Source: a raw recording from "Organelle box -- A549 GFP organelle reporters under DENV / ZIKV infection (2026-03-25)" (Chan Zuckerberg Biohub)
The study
Live A549 human lung adenocarcinoma cells, each well carrying one GFP-tagged organelle marker, were imaged in 3D every 6 h on a spinning-disk confocal in two uninfected wells, one with Dengue virus and one with Zika virus.

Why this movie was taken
It is one uninfected control field (well B3) of 29 fields filmed with this marker, for comparison with infected wells; it was not chosen for any event. Left: GFP-tagged ACTB, a marker for the actin cytoskeleton, as a maximum projection that may not span the whole cell depth, shown at gamma 0.7 with fixed contrast; the brightest parts can saturate. Right: label-free phase reconstructed from brightfield, one plane only. 0.353 µm per pixel. Four frames, at 0, 6, 12 and 18 h after the first; filming began a few hours after virus was added to the infected wells. Cells can move, divide or detach unseen between frames. No channel marks nuclei or infection, and bleaching, drift and focus are uncorrected. Fields of one well may overlap and are not independent replicates.

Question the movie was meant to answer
Without virus, how do cell number, shape and GFP-ACTB signal compare from frame to frame over 18 h?

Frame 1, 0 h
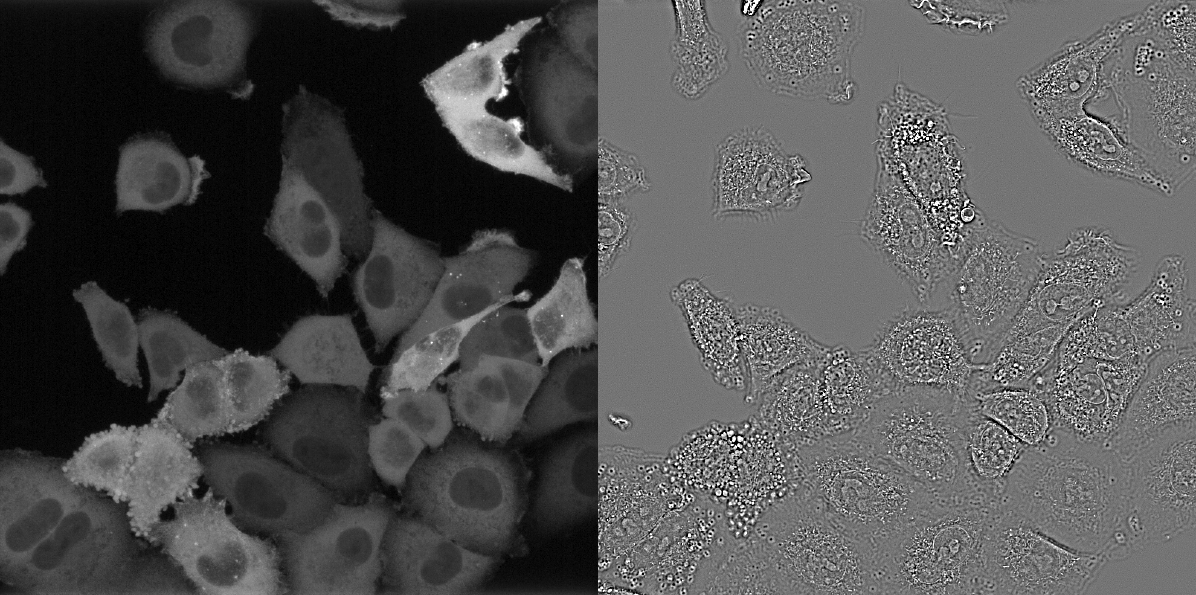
These A549 lung carcinoma cells grow as a loosely joined, subconfluent epithelial sheet, with crowded islands below and solitary cells in open space above, one of them seen only in phase and so carrying little or no tag. Their β-actin normally cycles between soluble monomer and filaments. Filaments form the cortex beneath the membrane, push out lamellipodia and ruffles, and brace cell contacts, and they are rebuilt when a cell rounds to divide. GFP-ACTB reports both pools. Here most of it fills the cytoplasm diffusely and leaves nuclei dark, so much of the tagged actin is probably monomeric or in a mesh too fine to resolve, with few distinct stress fibres.

Some cells are already in the division cycle. At the upper edge of the island, one cell has lost the dark nucleus: GFP-ACTB there is about 0.9 of the cytoplasmic level, against 0.5 to 0.7 in neighbours, and is broken by small dark threads, so its chromosomes are probably condensed and its nuclear envelope failing. To its right, two compact, phase-bright cells pressed together are probably recent daughters.

Filament-rich structures are clearest at cell margins, including a bright ruffle on one side of a lone cell. A brighter seam between two neighbouring nuclei at the lower left coincides with a line in phase, so a border between two cells is likely. Brightness differs severalfold between neighbours, probably from unequal expression or thickness.

Two bright cell pairs are studded with round protrusions, most heavily the lower one, where phase also shows a mass of globules. This looks like blebbing, where membrane bulges away from the cortex; stress, early death or post-mitotic respreading could each explain it, but virus cannot.

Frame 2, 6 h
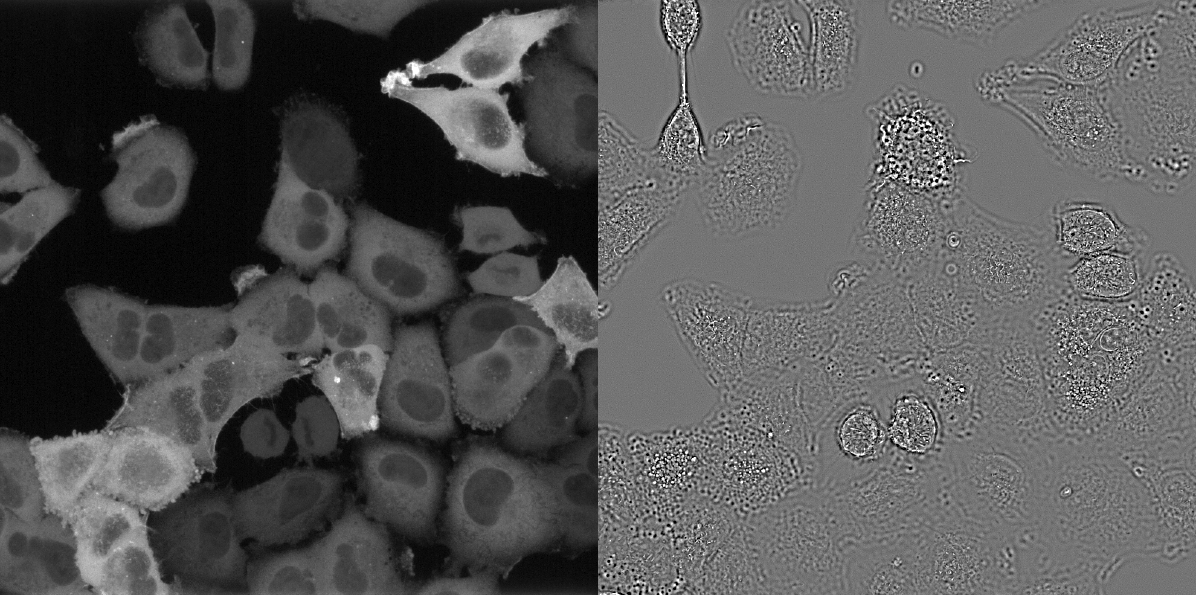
Uninfected cells are dividing and respreading. Where the cell with condensing chromosomes stood at 0 h, two flat cells now mirror each other across a sharp border, so they are probably its daughters. Beside the lower island, two rounded, phase-bright cells face each other with bar-shaped zones that exclude GFP-ACTB, probably condensed chromatin late in mitosis or just after cytokinesis. A similar compact pair sits at the upper right, and the single large cell at the top now appears as two, probably daughters. At the upper left, the cell seen only in phase at 0 h has become two thick bodies joined by a thread roughly 20 µm long, which could be a late cytokinetic bridge; their GFP-ACTB is barely above background.

The heavily blebbed bright pair persists with smaller protrusions, and the other blebbed pair appears to have flattened. This weakens the early-death reading and fits recovery or post-mitotic spreading; blebbing is known in spreading and dividing cells as well as in apoptosis [PMC6391022]. Fine actin-rich strands along a concave margin there suggest tension or retraction.

The lone cell's ruffle has moved to another side, so its protrusive actin has been rebuilt. The dim, vesicle-filled cell above the island has shortened from nearly 60 µm to about 35 µm, its granules now clustered, possibly from stress.

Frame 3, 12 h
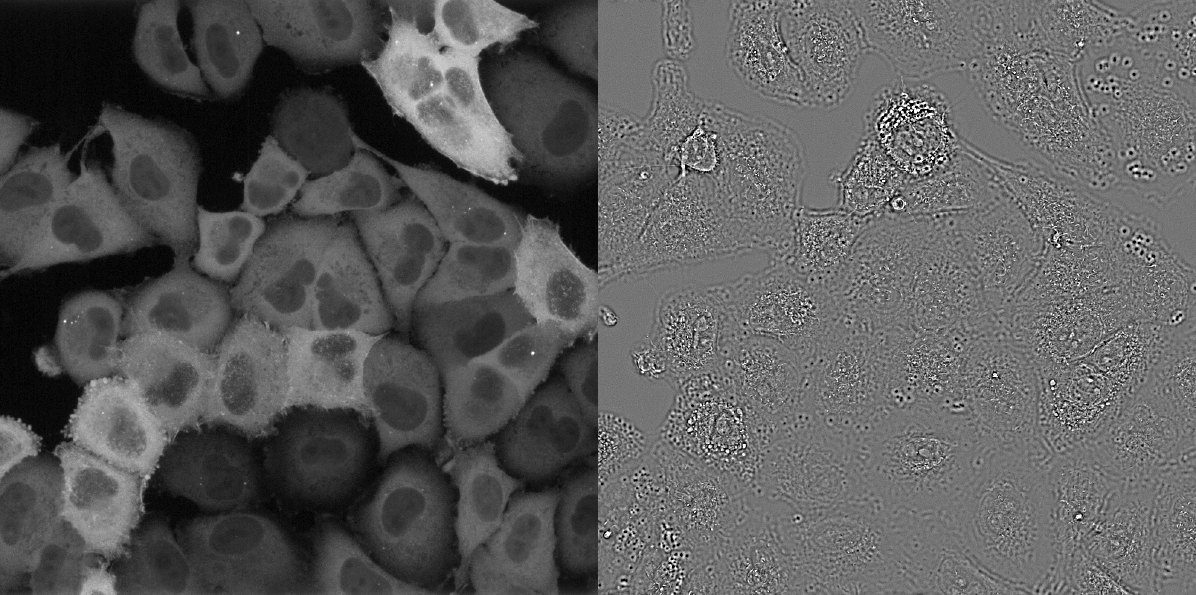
The sheet is completing divisions and closing its gaps. Two flat, dim cells with interphase-like nuclei now occupy the hole where the rounded pair sat, so they are probably its daughters, although dim neighbours could have crawled in. Respreading would require a rebuilt actin cortex and new adhesions, and thinning could contribute to their low GFP-ACTB signal. The compact pair at the upper right has probably flattened too. In the very bright group at the upper right, two nuclei have become four, three of them close together with thin bright seams between; division is likely, though bright cells could also have entered from beyond the edge.

Closely paired nuclei in the left part of the island now lie in separate, more distant cells, so those pairs were neighbours rather than binucleate cells; whether they were sisters cannot be told. The upper-left thread is gone and two blunt processes face each other there, consistent with abscission and respreading, though retraction would look similar.

The formerly lone cell has probably joined its left neighbours: its ruffle is gone, and thin actin strands cross a GFP-dark gap that phase shows is filled by cell material, probably an untagged cell. The bright, blebbed cells have separated but keep knobbly edges and clear nuclei, further weakening the early-death reading. The vesicle-filled cell persists with a visible nucleus. GFP-ACTB remains mostly diffuse, with no field-wide shift evident.

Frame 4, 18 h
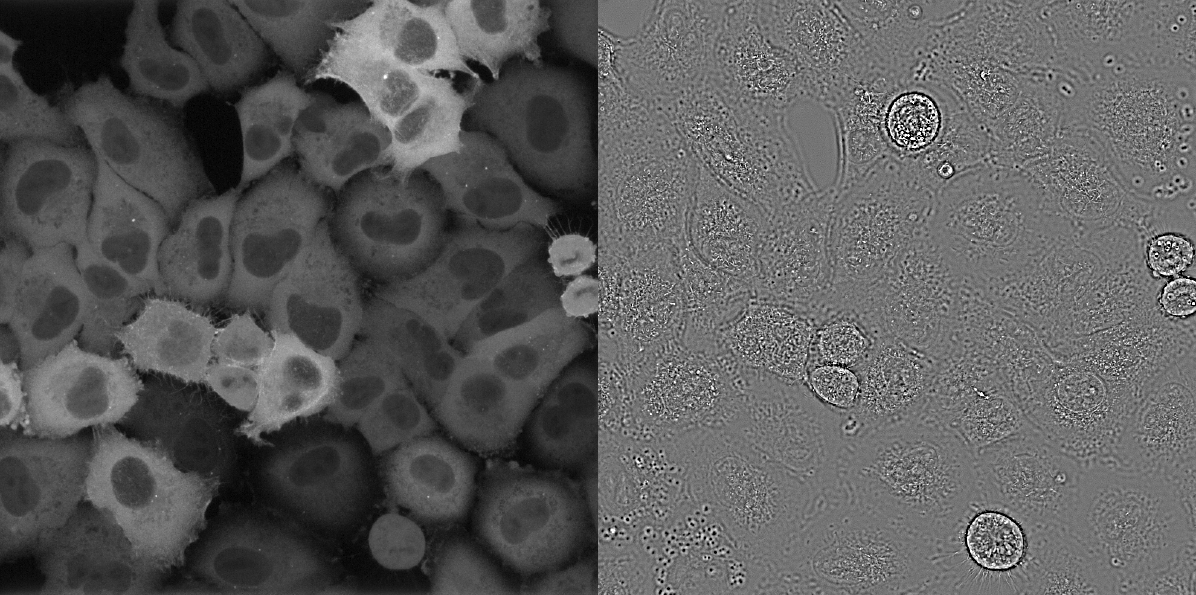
The uninfected sheet is still dividing and is now nearly confluent: cells have spread into the large gap on the left, leaving a narrow slit and a small bare corner. Most of the GFP-dark upper-left area is covered by cells visible only in phase, with a nucleus and cytoplasmic texture, so it is occupied by untagged cells. Several cells have rounded, which normally requires a contractile actomyosin cortex and weaker adhesion. The round, phase-bright cell at the bottom has a faint bar excluding GFP-ACTB, probably a metaphase plate, and fine fibres fan out from it, as retraction fibres tether mitotic cells in culture [PMC7614879]. The spiky pair at the right edge, probably from the bright cell there at 12 h, looks to be in late mitosis; its signal is about 1.6 times that cell's, as rounding and thickening could produce.

Within the bright chain, two compact, phase-bright cells are probably new daughters, their dark patches fitting re-forming nuclei. Neighbours bear fine actin spikes, either filopodia or retraction fibres.

Of the formerly blebbed pair, one cell has flattened and lost most knobs; the other, cut by the left edge, still carries large ones. Recovery is favoured for the first only, but survival for 18 h argues against early death in either. The vesicle-filled cell has probably rounded to a ball about 18 µm wide, its outline overlapping brighter neighbours, entering mitosis, detaching or dying. GFP-ACTB varies mainly between cells, with no clear field-wide trend over 18 h.

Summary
These uninfected A549 cells recycle β-actin between monomer and filaments, which lets them crawl, spread, hold neighbours and round up to divide. At 0 h they formed a loose sheet with solitary cells, one carrying an actin-rich ruffle, one cell probably entering mitosis, and two bright pairs covered in blebs. By 6 h a mirror-image pair had replaced the mitotic cell, the ruffle had changed sides, and facing rounded cells with GFP-ACTB-excluding bars indicated late mitosis. By 12 h two flat cells occupied that rounded pair's site, probably daughters that had rebuilt their cortex and adhesions, and nuclei in the brightest group had gone from two to four. Most blebbed cells flattened, favouring recovery over death, but one at the edge kept large knobs at 18 h.

By 18 h growth and spreading had nearly closed the sheet, with a probable metaphase cell and late-mitotic or newly divided pairs still present. A cell at the upper left with almost no GFP-ACTB was visible in phase from 0 h and became two by 6 h, so fluorescence alone undercounts cells. The vesicle-filled cell had probably rounded, with its fate unresolved. Six-hour gaps make all lineages inferences.

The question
Partly answered. Cell number rises: by eye, about 38, 47, 52 and the low to mid fifties at 0, 6, 12 and 18 h, give or take a few, including untagged cells and cells cut by the edge. The GFP-dark area falls from 39% to 8% of the field. Probable mitotic or just-divided cells at 0, 6 and 18 h show that division contributes, but migration into the field cannot be separated from it. Shape shifts from solitary, elongated or blebbed cells at 0 h towards broad, contacting cells at 12 and 18 h, with rounding around division. GFP-ACTB stays mostly diffuse in all four frames and varies severalfold between cells; its median over cell-covered area rises about 16% by 6 h and is back near its starting level at 18 h, so there is no sustained trend. Thickness, bleaching and focus prevent a firm intensity conclusion, and one field cannot represent the well.

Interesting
1. Paired or lobed nuclei recur, including two round nuclei apparently within the cell beside the vesicle-filled one at 0 and 6 h. Failed cytokinesis, aneuploidy or simply overlapping cells could explain this. The three close nuclei in the bright upper mass at 12 h more likely belong to separate cells, since thin bright seams run between them and the nuclei are further apart at 18 h. Confidence is moderate for unusual nuclei, low for multinucleation. Test with DNA and membrane dyes, full-depth stacks and imaging every few minutes.

2. The brightest GFP-ACTB cells often carry blebs, spikes or knotted edges. Excess tagged actin might alter the cortex, or contracted, thicker cells might merely look brighter: the right-edge pair at 18 h is about 1.6 times as bright as its probable parent. The association is moderately convincing, its cause unknown. Test by sorting expression levels, normalising to a volume dye and comparing untagged cells stained with phalloidin.

3. The vesicle-filled cell kept its granules through 12 h and had probably rounded by 18 h. Lysosomal or lipid storage, stress or senescence are possible; mitosis would argue against senescence. Shape alone cannot decide, because interphase cells losing adhesion round up much as mitotic cells do [PMC10165398]. Confidence is low. Test with LysoTracker, lipid and DNA dyes, a caspase reporter and frequent imaging.

